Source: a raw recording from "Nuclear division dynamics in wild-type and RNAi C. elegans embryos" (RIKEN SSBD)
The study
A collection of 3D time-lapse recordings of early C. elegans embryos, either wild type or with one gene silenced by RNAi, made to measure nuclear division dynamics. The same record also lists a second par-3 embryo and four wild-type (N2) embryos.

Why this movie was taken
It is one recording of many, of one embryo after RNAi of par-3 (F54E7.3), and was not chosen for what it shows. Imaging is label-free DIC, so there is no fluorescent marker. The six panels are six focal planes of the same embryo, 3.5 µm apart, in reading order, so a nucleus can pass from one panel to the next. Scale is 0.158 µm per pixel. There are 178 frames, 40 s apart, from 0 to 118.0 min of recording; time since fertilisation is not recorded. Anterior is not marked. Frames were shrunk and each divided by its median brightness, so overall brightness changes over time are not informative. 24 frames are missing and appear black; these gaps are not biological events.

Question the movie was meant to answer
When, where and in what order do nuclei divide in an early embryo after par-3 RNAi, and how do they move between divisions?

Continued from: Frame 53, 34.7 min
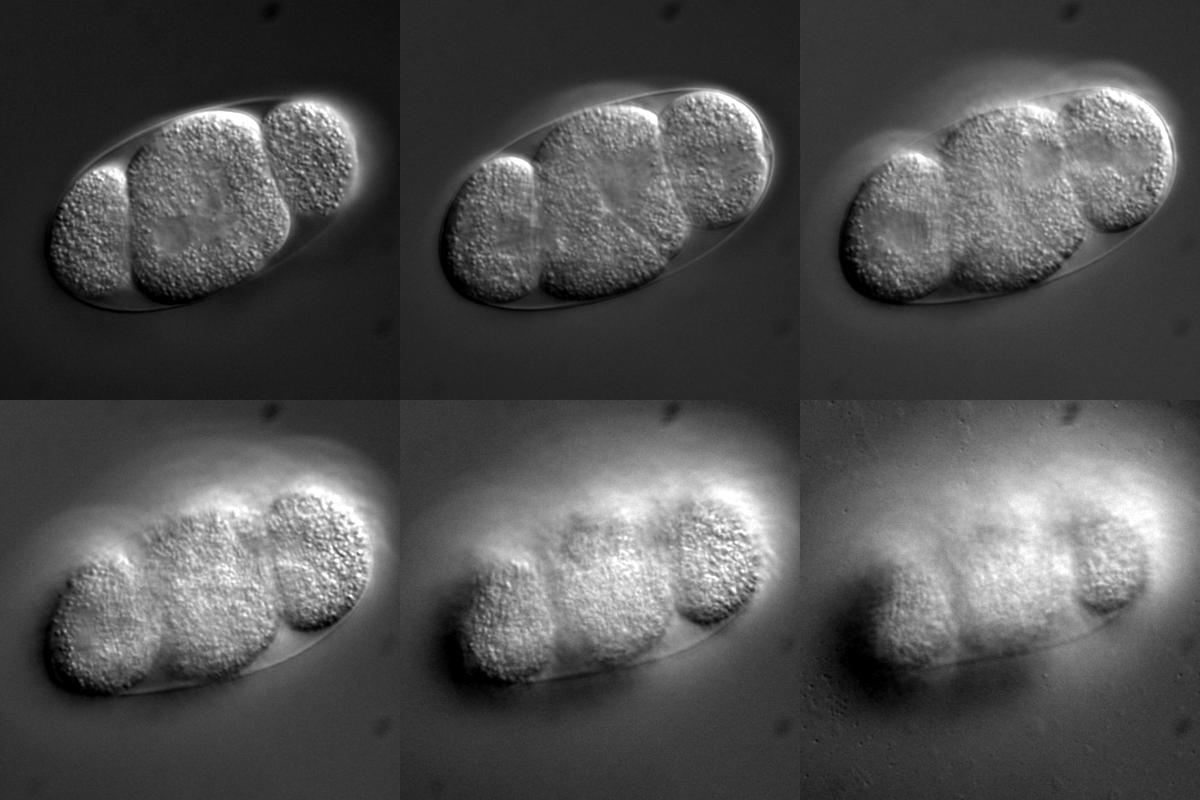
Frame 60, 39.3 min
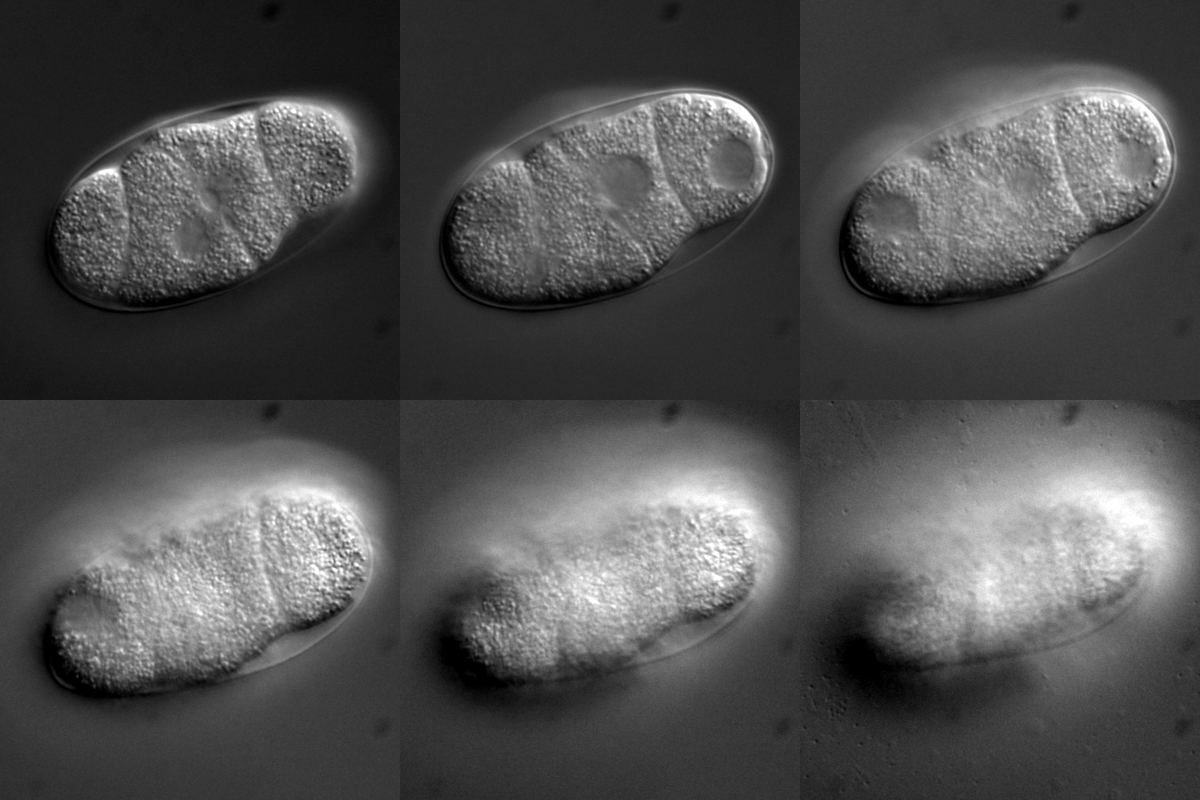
The four cells are back in interphase, rebuilding their nuclei and spreading against one another. The clear areas at 34.7 min have become four larger, rounder, similar-sized nuclei, roughly 6–7 µm across, probably as nuclear import refills them for DNA replication. All four still have sharp outlines at 39.3 min, so no cell has visibly entered the next mitosis, and this interval cannot test their division order.

The outer nucleus in the presumed anterior end cell has moved about 5–6 µm from its new contact to near the outer pole. The other end cell's nucleus also lies off-centre toward its outer side. Microtubules and dynein probably position them, although neither is resolved.

The end cells remain rounded until about 37 min, then flatten by 38.7 min as the notches fill in. Cortical tension is probably falling after cytokinesis, letting cadherin-based adhesion widen the contacts. The inner cells' oblique boundary now runs clearly between their two nuclei, confirming four cells in a skewed row.

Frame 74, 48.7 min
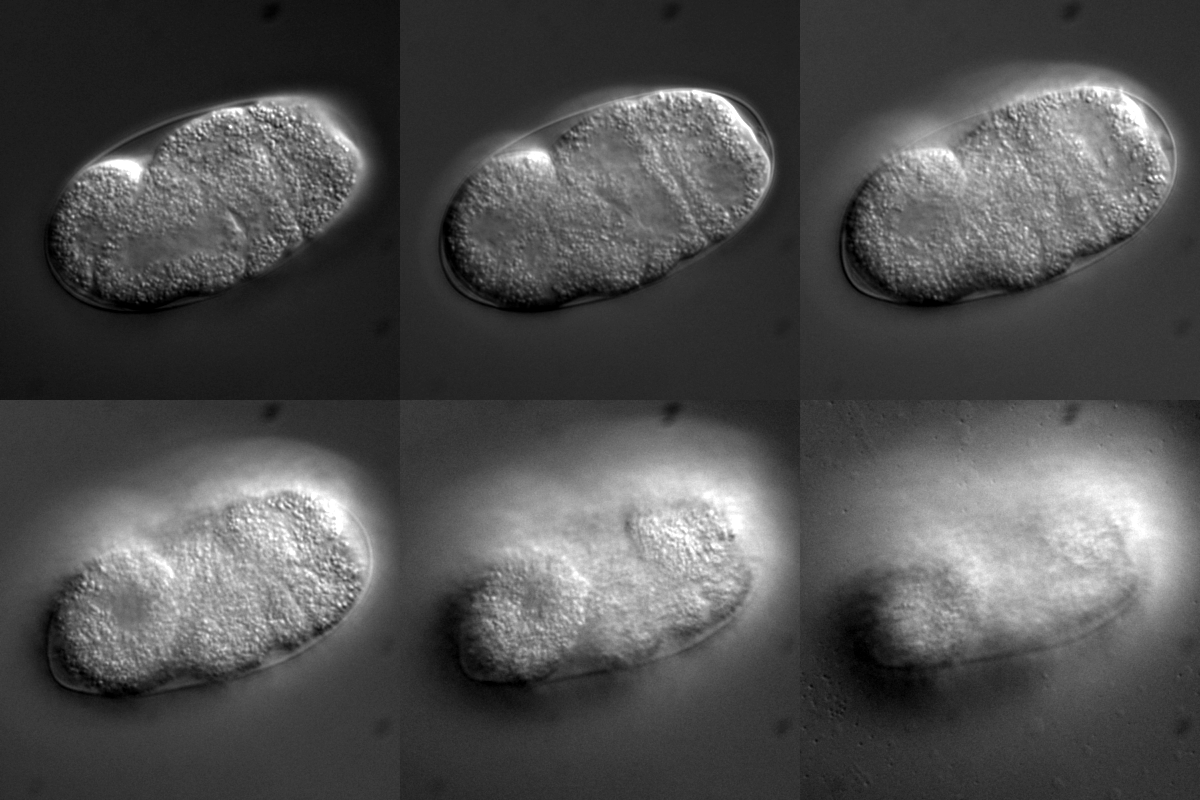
All four cells now leave interphase and enter mitosis close together. Their nuclei swell, probably by import, to about 8–9 µm by 44.0 min, and the nucleus near the anterior end cell's outer pole moves roughly 4 µm inward, perhaps drawn by its paired asters. The two anterior nuclei and the posterior inner one lose their crisp outlines between 45.3 and 46.7 min. The posterior end nucleus is still recognisable at 46.7 min and gone by 48.0 min, so its envelope breaks down about a minute later. In normal embryos P2 trails the AB daughters by longer than that, so this supports weakened cell-cycle asymmetry, but a short posterior lag is present.

By 48.7 min the posterior inner cell has a granule-free zone 15–20 µm long, probably a spindle near anaphase, aligned roughly with the embryo's axis. In the anterior end cell a clear zone stretches across that axis. In the posterior end cell, clear cytoplasm spans several planes, suggesting a spindle tilted in depth. That cell has also rounded up, opening a deep notch beside its neighbour, probably through mitotic cortical tension; its neighbour overlaps it in the upper plane. No cell shows clear cytokinesis yet.

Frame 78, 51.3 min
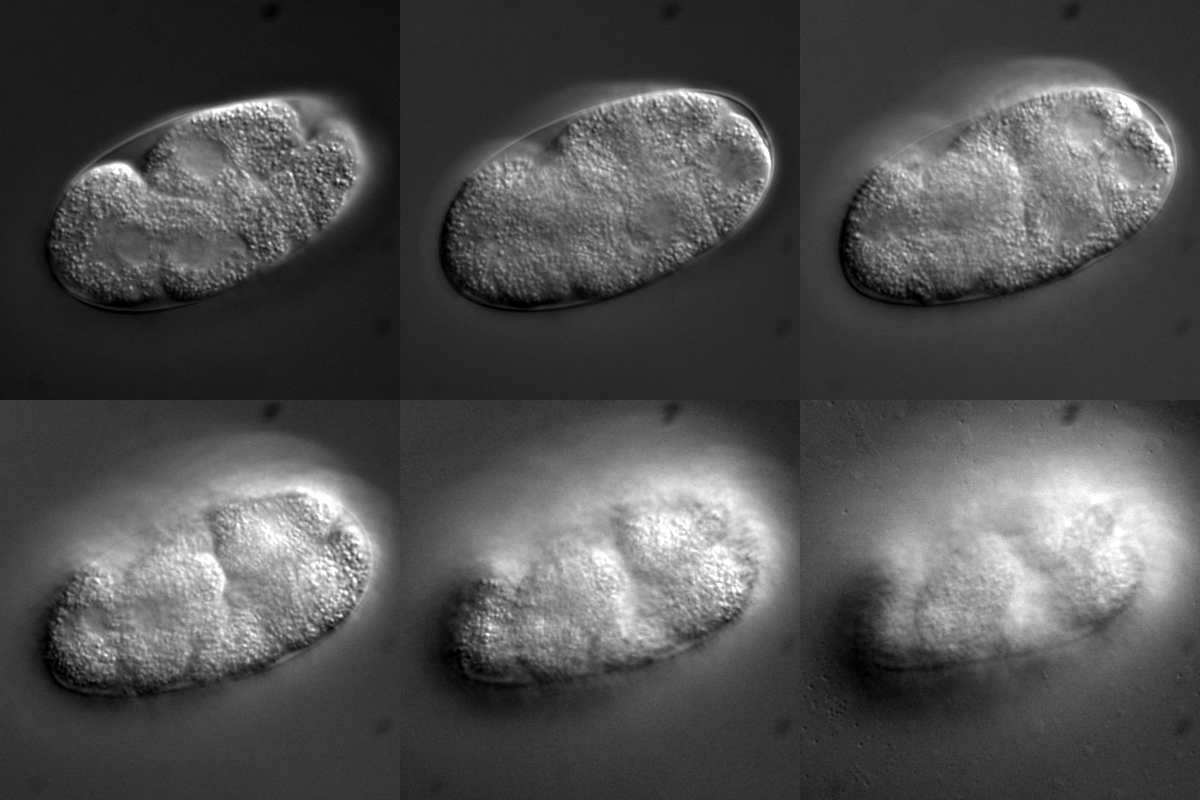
The four cells finish mitosis close together, taking the embryo toward eight cells, with the posterior end cell apparently last. At 49.3 min a furrow cuts into the presumed anterior end cell from its outer pole and separates lobes in deeper planes, while the two posterior cells still show elongated spindle regions. By 51.3 min paired nuclei lie on either side of the new boundary in the anterior end cell. Two more have reformed in the posterior inner cell, about 11–12 µm apart, with a cleft between them. The anterior inner cell probably has another pair, obliquely placed, like its clear regions at 48.7 min. New deep clefts suggest that the posterior end cell has also divided crosswise, but its daughter nuclei are still unclear, which fits the short lag with which it entered mitosis.

The posterior cleavages follow the embryo's axis, whereas the anterior spindles were apparently transverse or oblique, so spindle orientation is not uniform. All four cells share one short mitotic window, which supports weakened cell-cycle asymmetry, although the missing frames hide the exact order. As daughters separate, one from the posterior end cell probably slides over the middle cells, packing the row into layers.

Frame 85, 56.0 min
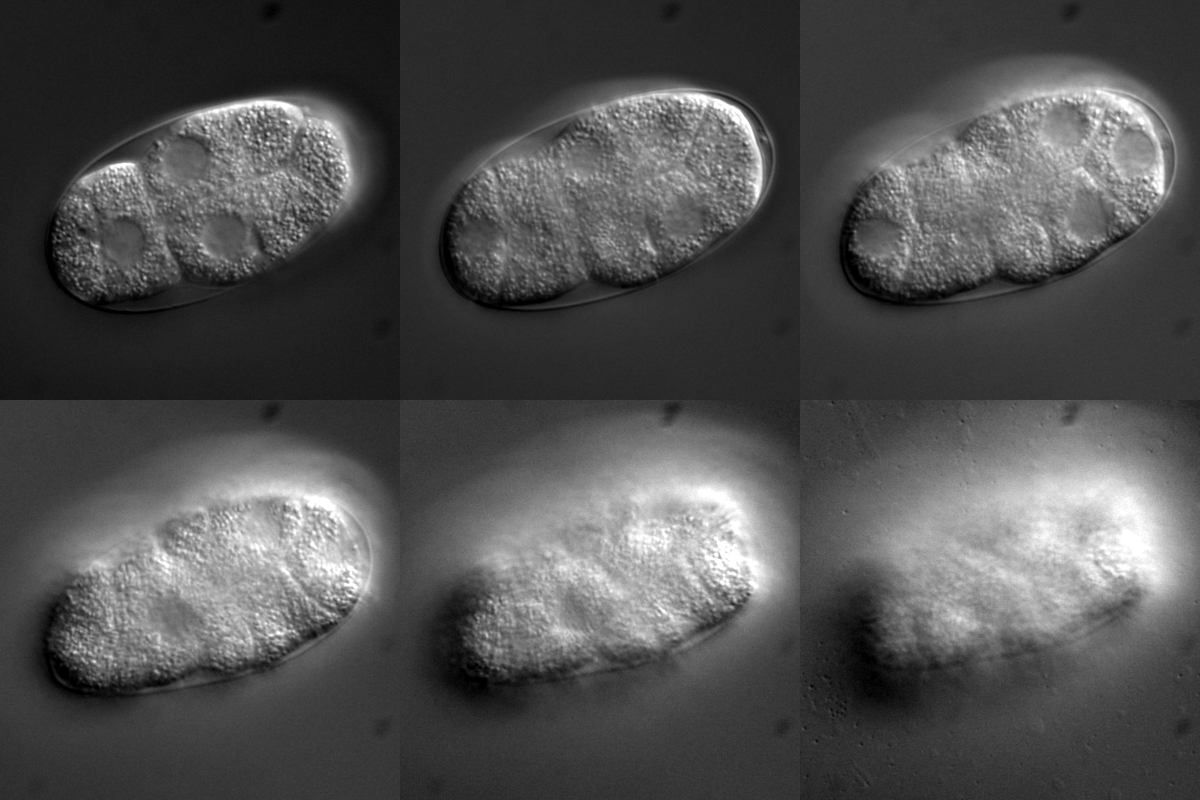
The embryo has completed the division to eight cells and is back in interphase, rebuilding and swelling its nuclei. By 56.0 min I can trace eight sharp-edged nuclei across the planes, about 7–9 µm wide. The posterior end cell's daughters, unclear at 51.3 min, are now probably accounted for by one nucleus at the posterior pole and another about 17 µm inward, deeper than the posterior inner pair. This supports its crosswise, depth-tilted division and the layered packing.

The posterior inner cell's daughter nuclei have moved from about 11 to 17 µm apart, probably positioned by microtubules and dynein. A firm boundary now separates them. The deep daughter is rounded at 52.0–52.7 min, then flattens against its neighbours by 54.7 min, probably as cortical tension falls and adhesion widens the contacts.

No nucleus lags visibly in mitosis, consistent with weakened cell-cycle asymmetry. With all eight in interphase, however, the next division order remains untested.

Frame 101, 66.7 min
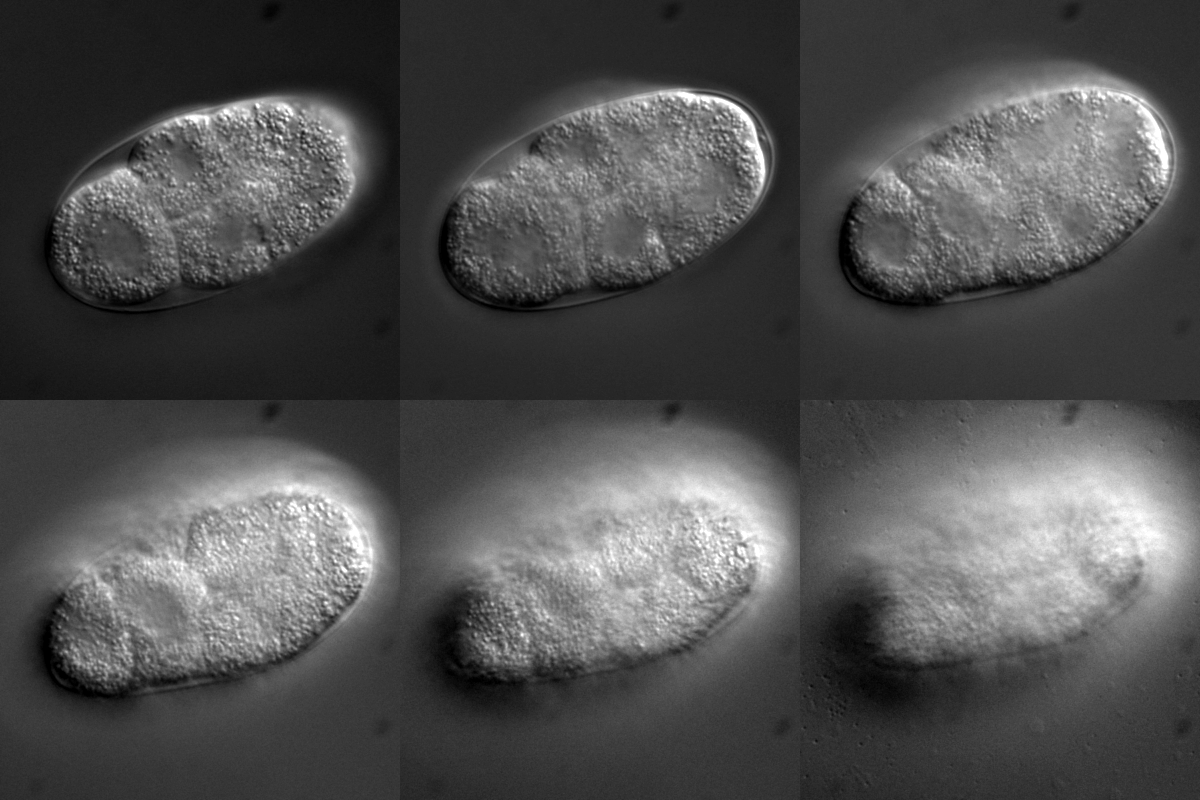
The eight cells finish interphase and begin the next mitosis, but no longer in step. All eight nuclei persist through 61.3–63.3 min, many swelling to roughly 9 µm, probably through continued import before mitosis. The three nuclei toward the presumed anterior pole then blur by 64.7–65.3 min and are replaced by diffuse clear zones at 66.7 min, so their envelopes have probably broken down and spindles are forming. Two upper nuclei near mid-embryo follow at about 65.3–66.7 min. The posterior-pole nucleus, its deep sister and the upper posterior nucleus still have recognisable outlines at 66.7 min, a lag of about 2 min or more. Mitotic entry thus sweeps from anterior to posterior.

The order resembles the wild type, where AB descendants lead the posterior lineage. This qualifies my earlier evidence for lost cell-cycle asymmetry: some timing difference remains, perhaps from incomplete knockdown or PAR-3-independent cues.

Notches reopen beside the upper posterior cell and the deep cell as they round up, probably because mitotic cortical tension rises. No new cleavage is clear, so the embryo still has eight cells.

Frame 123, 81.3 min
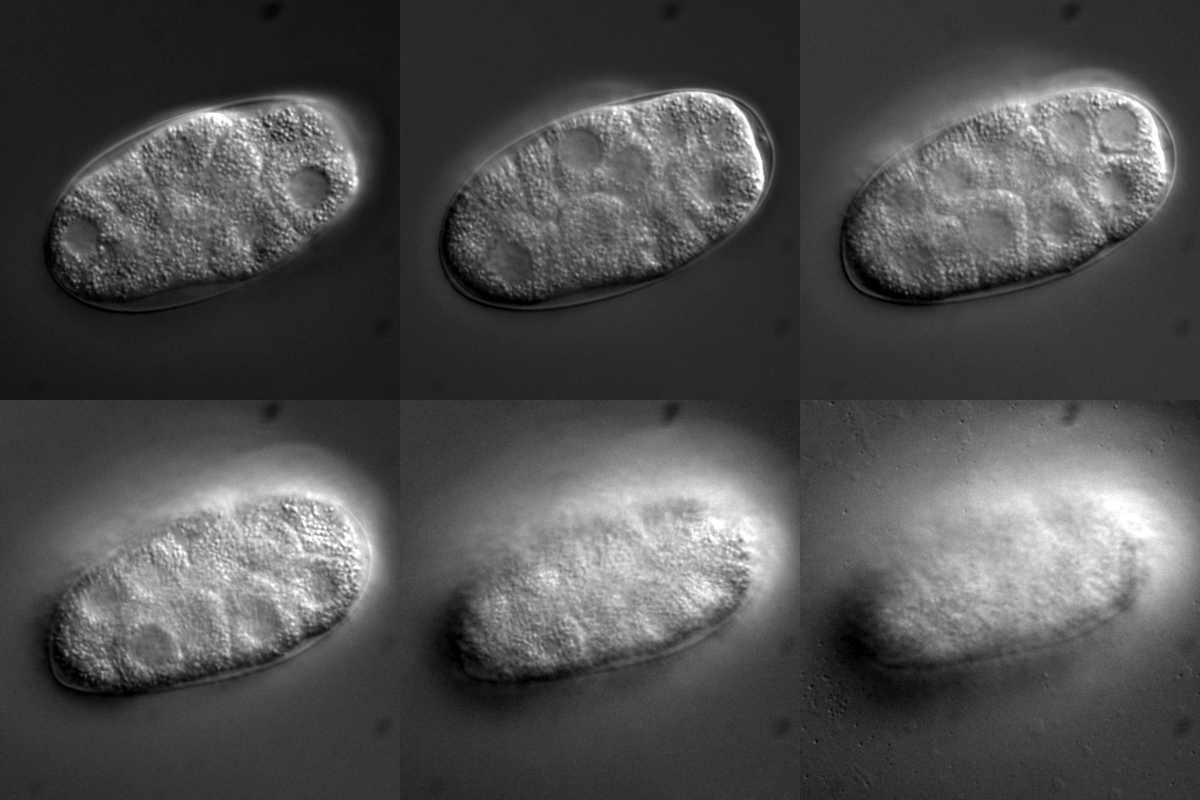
The embryo carries its eight cells through another mitosis and returns to interphase, probably with close to sixteen cells. The presumed anterior cells go first. By 68.0–69.3 min deep furrows separate cells at that end, and a nucleus is already re-forming in one of them. The upper posterior cell then has two clear regions, probably an anaphase spindle. The posterior-pole nucleus, still outlined at 66.7 min, has broken down by 69.3 min, and nuclei become clear again near that pole only between about 72 and 74 min. The posterior cells therefore still lag by a few minutes, which strengthens the previous note's case for residual cell-cycle asymmetry.

The daughter nuclei then swell, probably through nuclear import. One near the anterior pole grows from about 5 to 6–7 µm between 74.0 and 81.3 min. I can trace at least eleven nuclei at 81.3 min; some middle and deep ones may be hidden, so the missing few need not be undivided cells. The notch at the anterior pole persists to 76.7 min, then smooths out, probably as cortical tension falls and adhesion compacts the cells.

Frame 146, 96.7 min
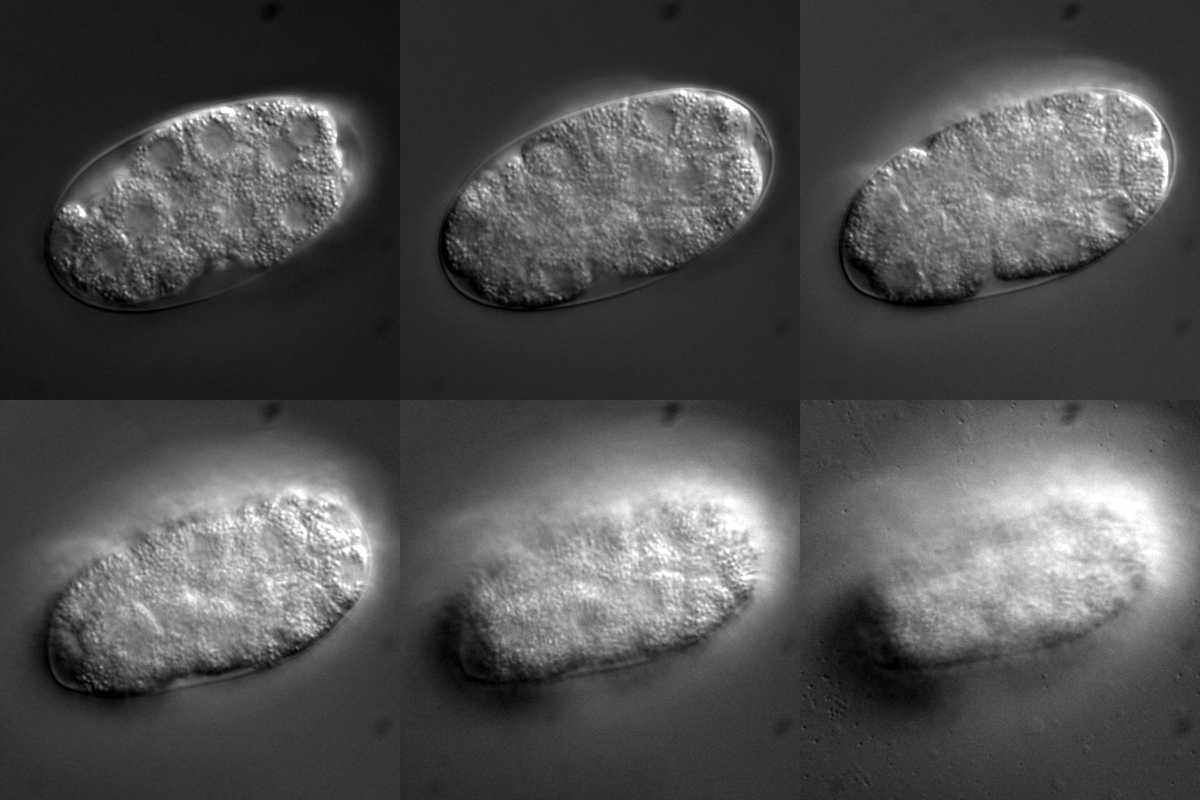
The embryo takes most, perhaps all, of its cells through another mitosis, beginning near mid-embryo and at the presumed anterior end. An upper mid-embryo nucleus loses its outline first, by 87.3–88.0 min, and its cell shows an elongated spindle region by 89.3 min. The upper anterior nucleus swells from about 7 to 9 µm by 86.7 min, probably through import, and loses its outline by 89.3 min. By 91.3 min that cell notches at the pole between two clear regions, and by 94.0 min two nuclei have re-formed there. They lie side by side across the long axis, so its spindle was roughly transverse.

Other middle nuclei stay sharp until about 91 min. The posterior-pole nucleus stays sharp until 92.0 min and is lost by 94.0 min, when a deep posterior one is still outlined. The posterior cells therefore trail the first by about 5 min or more, so some cell-cycle asymmetry survives, through incomplete knockdown or PAR-3-independent cues, although the leader is not the most anterior cell.

At 96.7 min the upper plane holds about six smaller nuclei, where two were clear at 81.3 min, so the superficial cells have divided into a denser layer. The embryo has probably passed sixteen cells, but the deep planes are too indistinct for a count. Surface notches remain, probably because the new daughters are still rounded.

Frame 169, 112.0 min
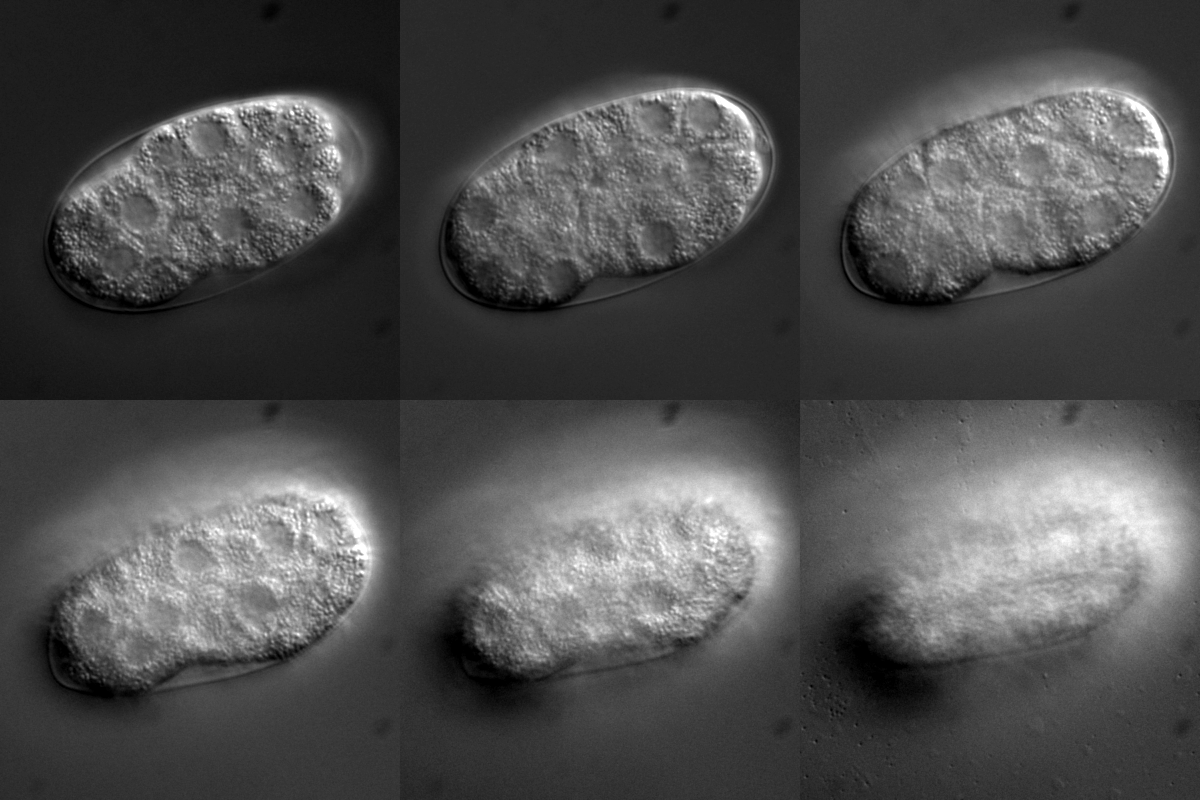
The embryo has finished this round of mitosis and spends most of the interval in interphase, with nuclei re-formed through its depth. By 102.0–104.0 min, clear nuclei replace the indistinct granules in the middle planes. At 112.0 min I can trace roughly twenty across the planes, and no visible cell is clearly in mitosis. This supports passing sixteen cells, although deep ones may be missed.

The lagging posterior-pole cell has probably divided: from 97.3–98.0 min two nuclei lie there, about 8 µm apart, where one was clear before. They are the last of the upper nuclei to re-form, as expected from the late breakdown. They draw to within about 6 µm by 106.0 min, probably as the rounded daughters flatten together, and by 112.0 min one lies in the next plane. A new nucleus appears in the upper plane after 104.0 min; division or movement from below could explain it.

Most small notches smooth out as adhesion probably compacts the cells. One cleft on the flank instead broadens into a lasting concavity across several planes, probably reflecting abnormal packing. Inward cell movement is possible, but no cell is seen to ingress.

